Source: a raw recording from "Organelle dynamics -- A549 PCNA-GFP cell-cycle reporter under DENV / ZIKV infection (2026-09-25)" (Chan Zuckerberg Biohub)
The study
Live A549 human lung adenocarcinoma cells, endogenously tagged with PCNA-GFP, were left uninfected or infected with Dengue or Zika virus at MOI 5 (70,000 cells seeded per well) and imaged in 3D on a correlative label-free and light-sheet microscope. The collection pairs this cell-cycle reporter with label-free imaging; 33 fields were filmed per condition.

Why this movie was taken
It is one uninfected control field, not chosen for what it shows. Left: PCNA-GFP in white, a reporter of DNA replication foci in S phase. Right: label-free phase of the same field, one plane. There are 91 frames, 30 min apart, from 3 to 48 h after the other wells of the plate were infected; 0.227 µm per pixel. Fluorescence is a projection that may not span the cells' whole depth, reduced in size, with gamma 0.55 and fixed contrast; the brightest parts can saturate. Bleaching, drift and focus are uncorrected. The machine-predicted nucleus and membrane channels are not shown. Fields of one well can overlap, so they are not independent replicates.

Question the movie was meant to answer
Without virus, how do PCNA signal and cell appearance behave over the recording, as a baseline for the infected wells?

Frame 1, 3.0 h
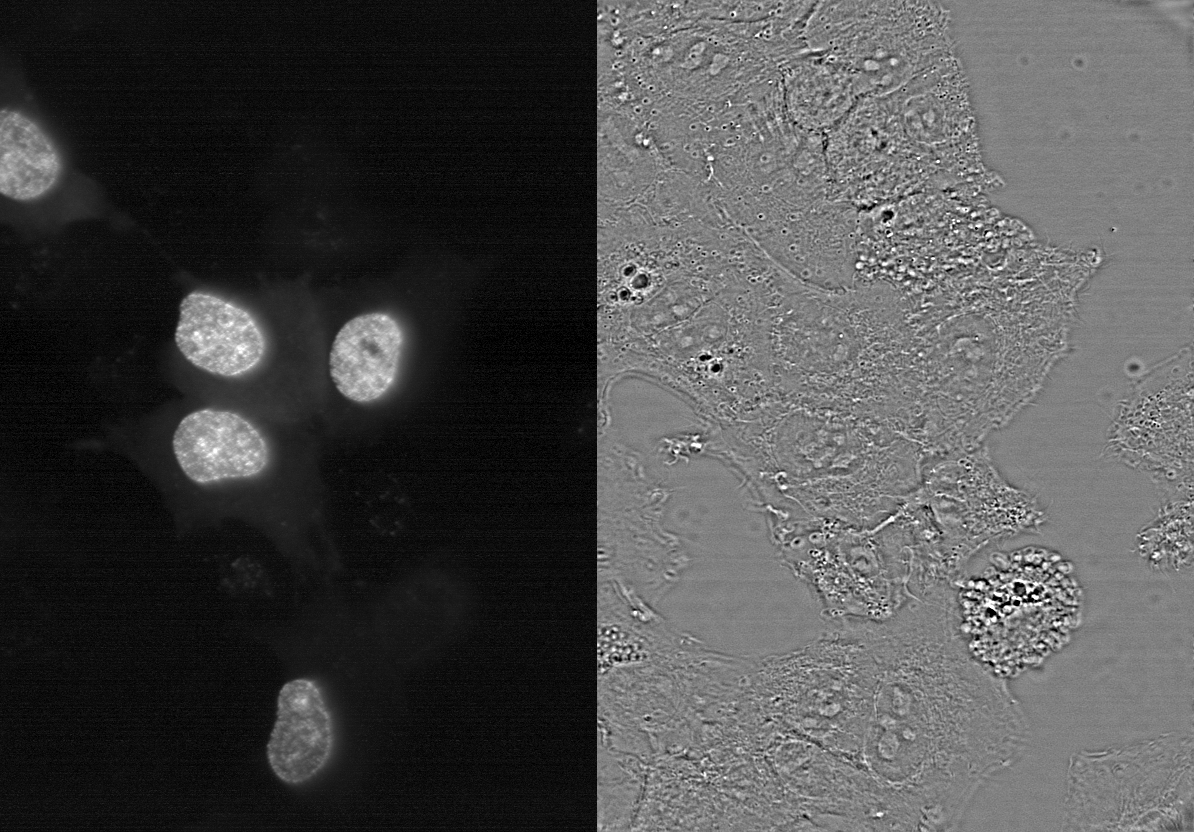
These are A549 cells, an epithelial lung cancer line growing as a flat, incomplete sheet with free edges and open gaps. PCNA is the ring-shaped clamp that holds DNA polymerases on their template. From other work, tagged PCNA is even in G1 and G2 nuclei, forms foci that grow larger and brighter through S phase, and spreads into the cytoplasm when the nuclear envelope breaks down (PMC5464964). With no virus added, this field will show the cycling, movement and death these cells undergo on their own, against which infected wells can be judged.

Five nuclei now hold strong PCNA-GFP, while phase shows clearly more nuclei, with nucleoli, that have little or none. Those cells may lack a working tagged allele or express little PCNA, so their cycle stage cannot be read. All five bright nuclei are mottled rather than smooth, so most are probably in S phase. The lowest one has PCNA along its rim and in a dense internal patch, which suggests mid to late S, though a single projection cannot prove it.

Most cells are well spread. One rounded cell at the sheet's edge is packed with granules and has only a faint haze of signal; it may be stressed, dying, poorly attached or rounding before mitosis, and one frame cannot decide.

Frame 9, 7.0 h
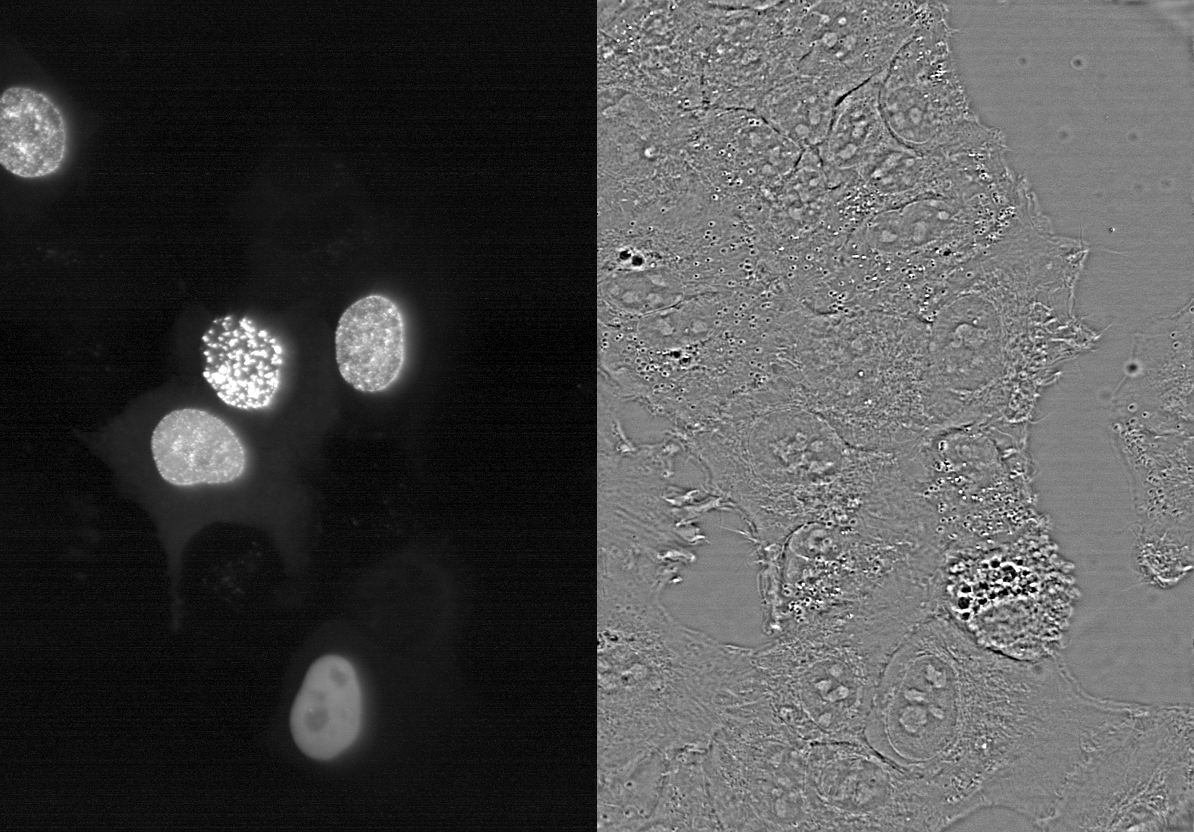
Two cells are moving through S phase out of step, so this field is unsynchronised. In the upper cell of the neighbouring pair, fine PCNA mottling sharpens into discrete foci by about 4.5 h, then into fewer, larger, very bright clusters over a dim nucleoplasm by 7 h. This fits a switch to late-replicating heterochromatin, where many clamps load close together. The lowest cell is further along: its foci coarsen through 5.5 h, only a few remain at the rim at 6 h, and by 6.5 h PCNA is smooth except at dark nucleoli. It has probably finished replication and entered G2; in other work, foci are brightest just before S phase ends and are absent in G2 (PMC5464964). The pair's lower cell and the right-hand cell stay finely mottled, so their stage is uncertain.

The rounded granular cell has neither divided nor detached in 4 h, so it was not in mitosis at the start; it is living in a poorly spread state whose cause is not shown. Neighbouring cells extend ruffled edges and narrow the gap in the sheet.

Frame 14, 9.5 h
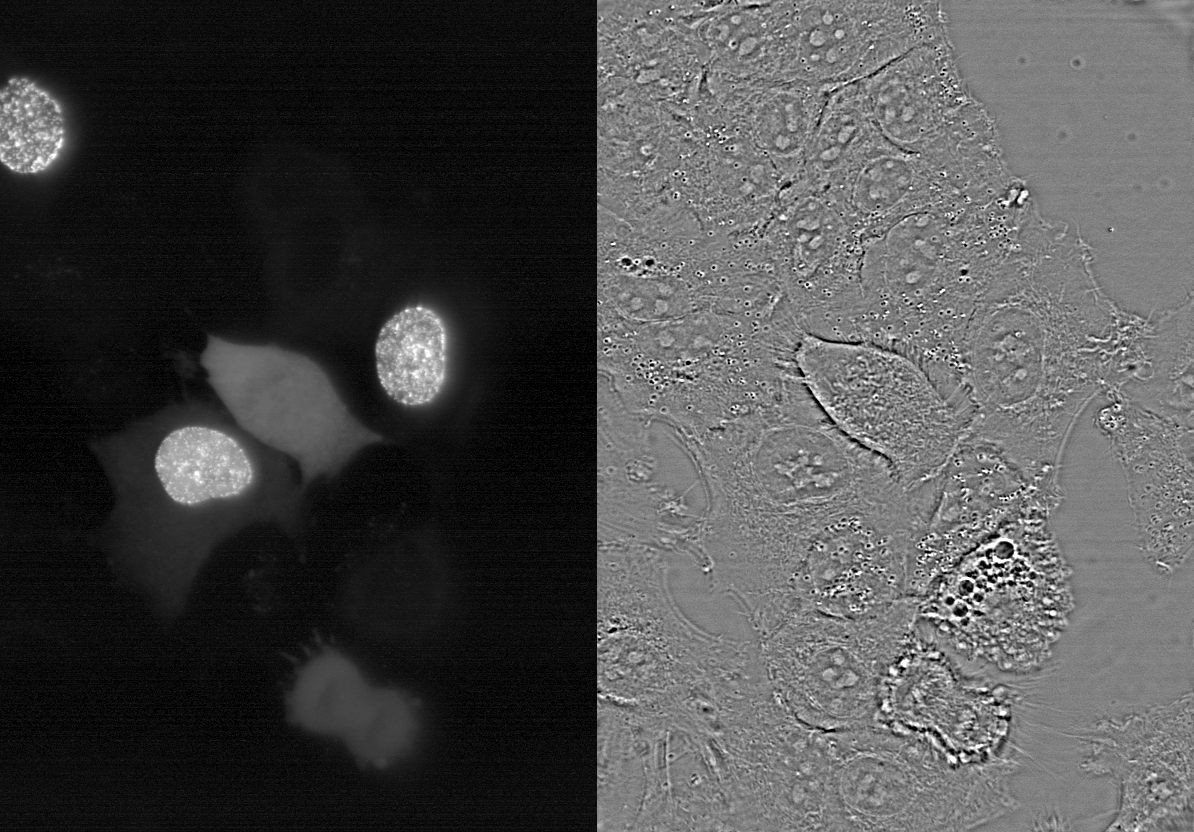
Two cells pass from replication into mitosis, supporting the G2 reading. The upper cell of the pair gathers PCNA into still fewer, larger clusters at 7.5 h, then by 8 h its nucleus is nearly smooth with dark nucleoli, as expected when the last clamps unload. By 9.5 h PCNA fills the whole cell and the nuclear outline and nucleoli are gone in phase: the envelope has broken down, only 1 to 2 h after the foci vanished. The lowest cell took about 3 h. It begins retracting by 9 h, while PCNA remains mostly nuclear; by 9.5 h PCNA is cell-wide and the cell is pinched at its middle, trailing retraction fibres, so it is probably in anaphase or early cytokinesis. The signal dims mainly because nuclear PCNA spreads into a larger volume, not necessarily because it is destroyed.

The right-hand and far-left nuclei sharpen into brighter foci, making S phase more likely in both. The granular cell develops larger vacuoles but stays attached and whole, so vacuolation here is not in itself a sign of death.

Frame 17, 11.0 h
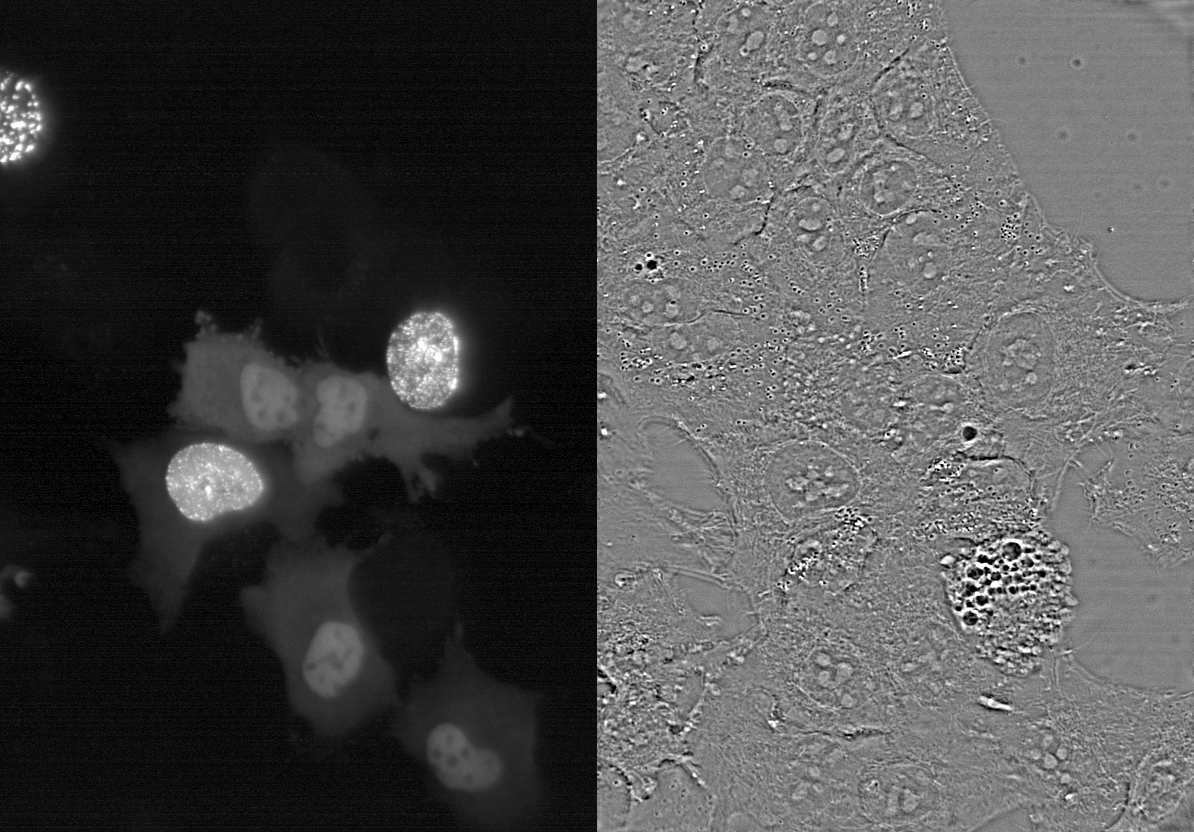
Both mitotic cells complete division, confirming the earlier reading. The lower cell has two spread daughters with re-formed nuclei by 10 h. The upper cell cleaves into two blebbing daughters joined by a narrow bridge at 10 h, and by 10.5 h they are flattening and PCNA marks their nuclei. Anaphase and most of furrowing therefore fit within about 30 min. All four daughter nuclei are smooth with dark nucleoli and no foci, as expected in early G1 before clamps load. Nuclear contrast rises, probably through import after the envelope re-forms, but much PCNA is still cytoplasmic.

The far-left nucleus resolves into large, separate clusters over dim nucleoplasm, indicating late S. The right-hand nucleus is also coarsening, while the pair's remaining cell stays finely punctate.

At the lower-left edge, a nearly unlabelled cell contracts on retraction fibres at 10 h, is notched into two lobes at 10.5 h and flattens by 11 h, so it probably divided at the edge of view. The granular cell stays rounded and attached as its vacuoles multiply.

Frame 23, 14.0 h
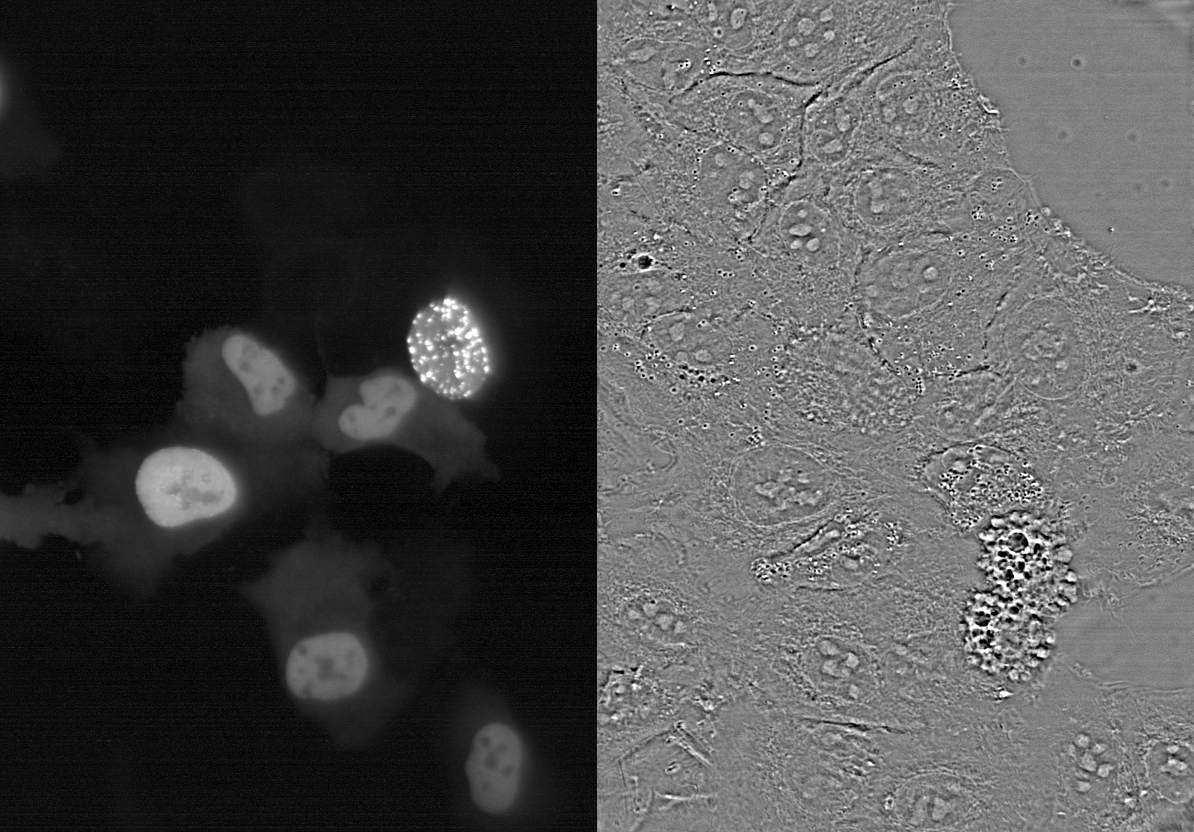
Replication is ending in two cells while a third enters late S. The far-left nucleus, at the edge of view, loses its clusters by 12 h, consistent with clamp unloading and entry into G2. In the pair's remaining cell, fine PCNA foci fade gradually from about 12 h, leaving a smooth nucleus with dark nucleolar areas by 14 h. It probably enters G2 too: its nucleus has grown from about 270 to 310 µm², against roughly 140 to 220 µm² in the newborn daughters, although it never showed a clear large-cluster stage. The right-hand nucleus resolves into large clusters over dim nucleoplasm, as in late S.

All four daughters still lack foci about 4 h after division, fitting G1. Their cytoplasmic haze fades relative to the nuclei, probably through continued PCNA import.

The vacuolated cell contracts into a ball on retraction fibres at 13.5 h, then becomes two bubbling lobes by 14 h, each holding some of the vacuoles. This looks like mitosis and cytokinesis; apoptotic blebbing is less likely, since bubbling is also normal in the labelled daughters here. Neighbouring cells spread into the left-hand gaps.

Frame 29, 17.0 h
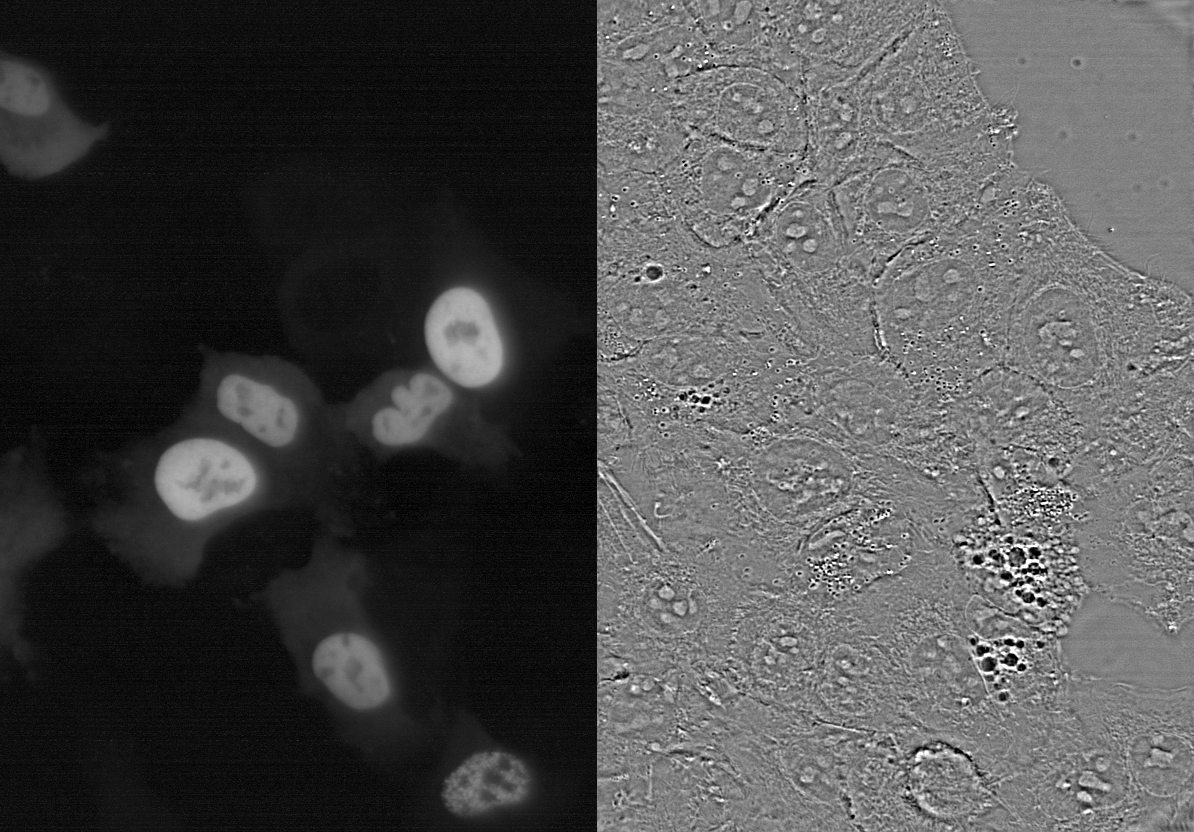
The far-left cell goes through mitosis at the edge of view. Its nucleus had been smooth since 12 h; PCNA fills the cell at the margin at 14.5 to 15 h, with a retraction fibre, and a nucleus re-forms by 15.5 to 16 h, so its G2 lasted about 2.5 h. Cleavage lies outside the field, but the cell left in view is probably a daughter.

Replication ends in one cell and begins in another. The right-hand cell loses all its large PCNA clusters between 14.0 and 14.5 h and then stays smooth around dark nucleoli, fitting rapid clamp unloading and at least 2.5 h of G2. The pair's remaining cell also stays smooth.

One daughter of the lower division becomes patchy at 15.5 h and clearly punctate by 16 h, early S after a G1 of about 6 h. Its sister remains focus-free, so the two have already diverged.

The vacuolated cell's lobes flatten side by side, each with its own vacuoles, while their outer margin still bubbles; this favours completed division.

A cell lacking obvious PCNA-GFP rounds at 16 h and flattens by 16.5 h; two adjacent nuclei there at 17 h suggest division. A neighbour below is rounded from 16.5 h, probably in mitosis.

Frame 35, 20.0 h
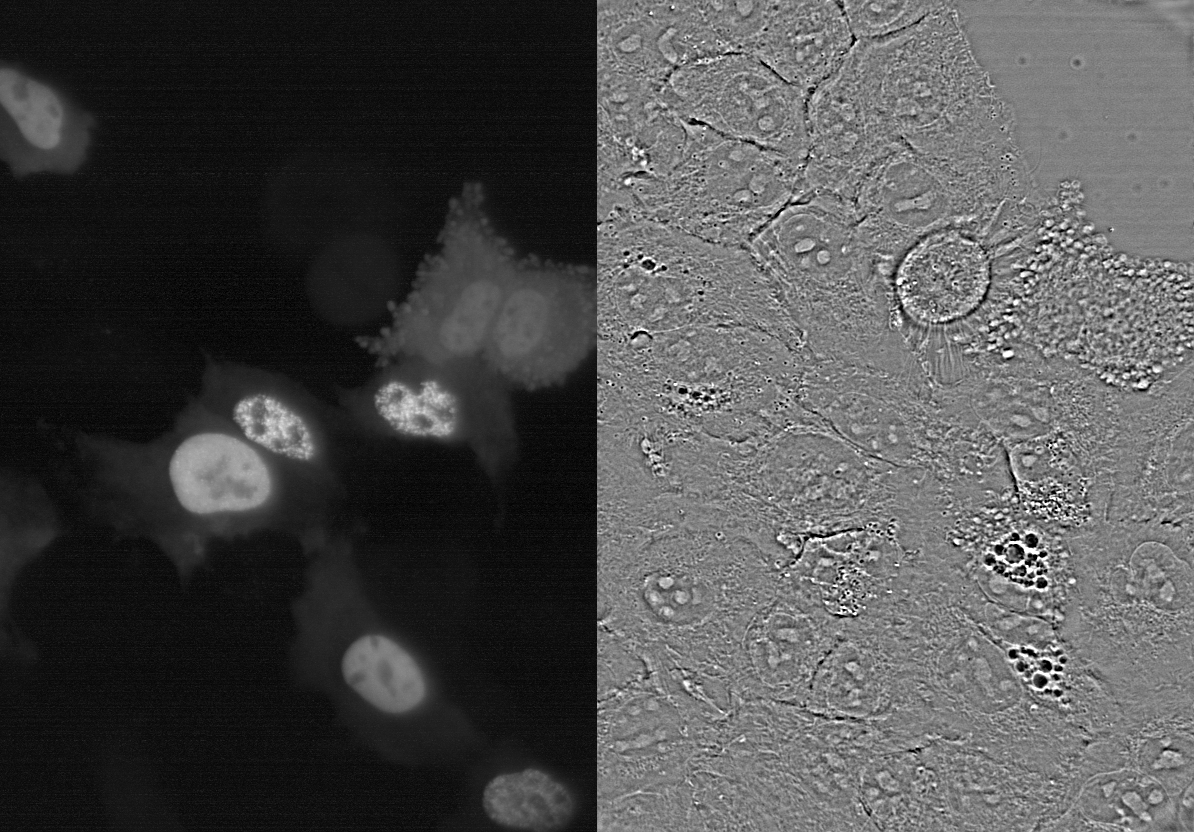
The two sisters from the upper division start replicating together while the right-hand cell goes through mitosis. The first patches appear in the lobed sister at 18.5 h, and both nuclei fill with bright PCNA foci by 19 h, as expected when clamps load at newly fired origins. Their G1 lasted about 9 h. Such close timing probably reflects shared inherited levels of cell-cycle regulators, yet the other sister pair has split: one was punctate by 16 h, while the other remains smooth 10 h after birth.

The right-hand cell ends about 4 h of G2. It rounds by 19 h with cell-wide PCNA and a faint darker band, probably a metaphase plate excluding PCNA, then cleaves into blebbing daughters by 19.5 h. By 20 h PCNA marks two re-forming nuclei. An almost unlabelled neighbour now rounds on retraction fibres, probably entering mitosis.

The pair's remaining cell stays smooth, about 6 h into probable G2. The two vacuolated cells now have separate nuclei on either side of a clear boundary, which confirms that the vacuolated cell divided. Spreading cells close the gap beside them.

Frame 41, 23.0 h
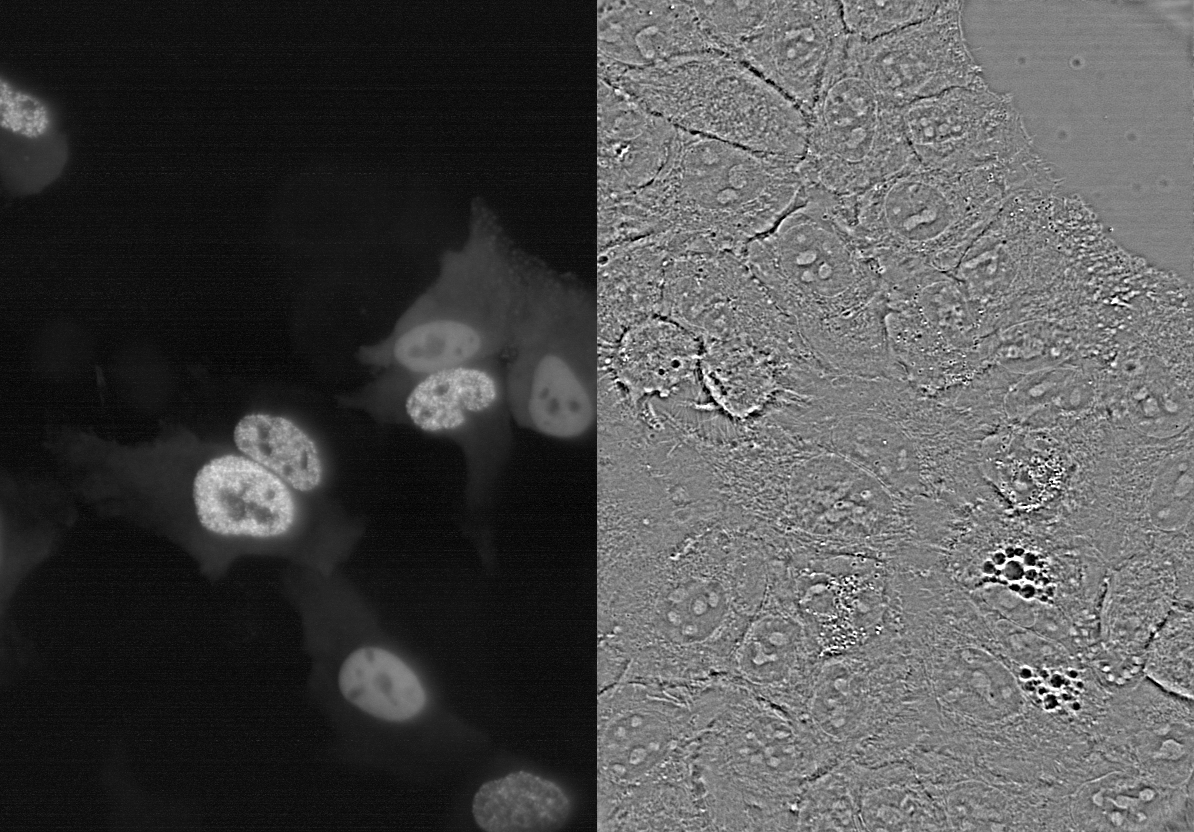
The pair's remaining cell starts a new round of PCNA loading without having divided. Its smooth nucleus fills with foci between 20.0 and 20.5 h, and they brighten around the dark nucleoli by 21 h, as expected when many origins fire. It has probably skipped mitosis and is replicating again: before this its nucleus measured about 310 to 330 µm², as large as the right-hand nucleus in G2 (about 300 µm²) and well above G1 daughters (mostly 150 to 220 µm²). A very long G1 is harder to fit with its earlier mottling, but DNA content is not measured.

The upper division's sisters remain in S phase: their PCNA becomes finer and more evenly spread as their nuclei enlarge. The probable daughter of the far-left cell, at the upper left margin, gains foci by 21.5 h, after a G1 of about 6 h. One lower sister stays focus-free about 13 h after birth, widening the G1 spread.

The right-hand daughters stop blebbing and regain nuclear PCNA contrast, fitting early G1. Several cells lacking obvious PCNA-GFP round briefly, showing only a faint haze; one on the left cleaves by 23 h, so these cells are also cycling.

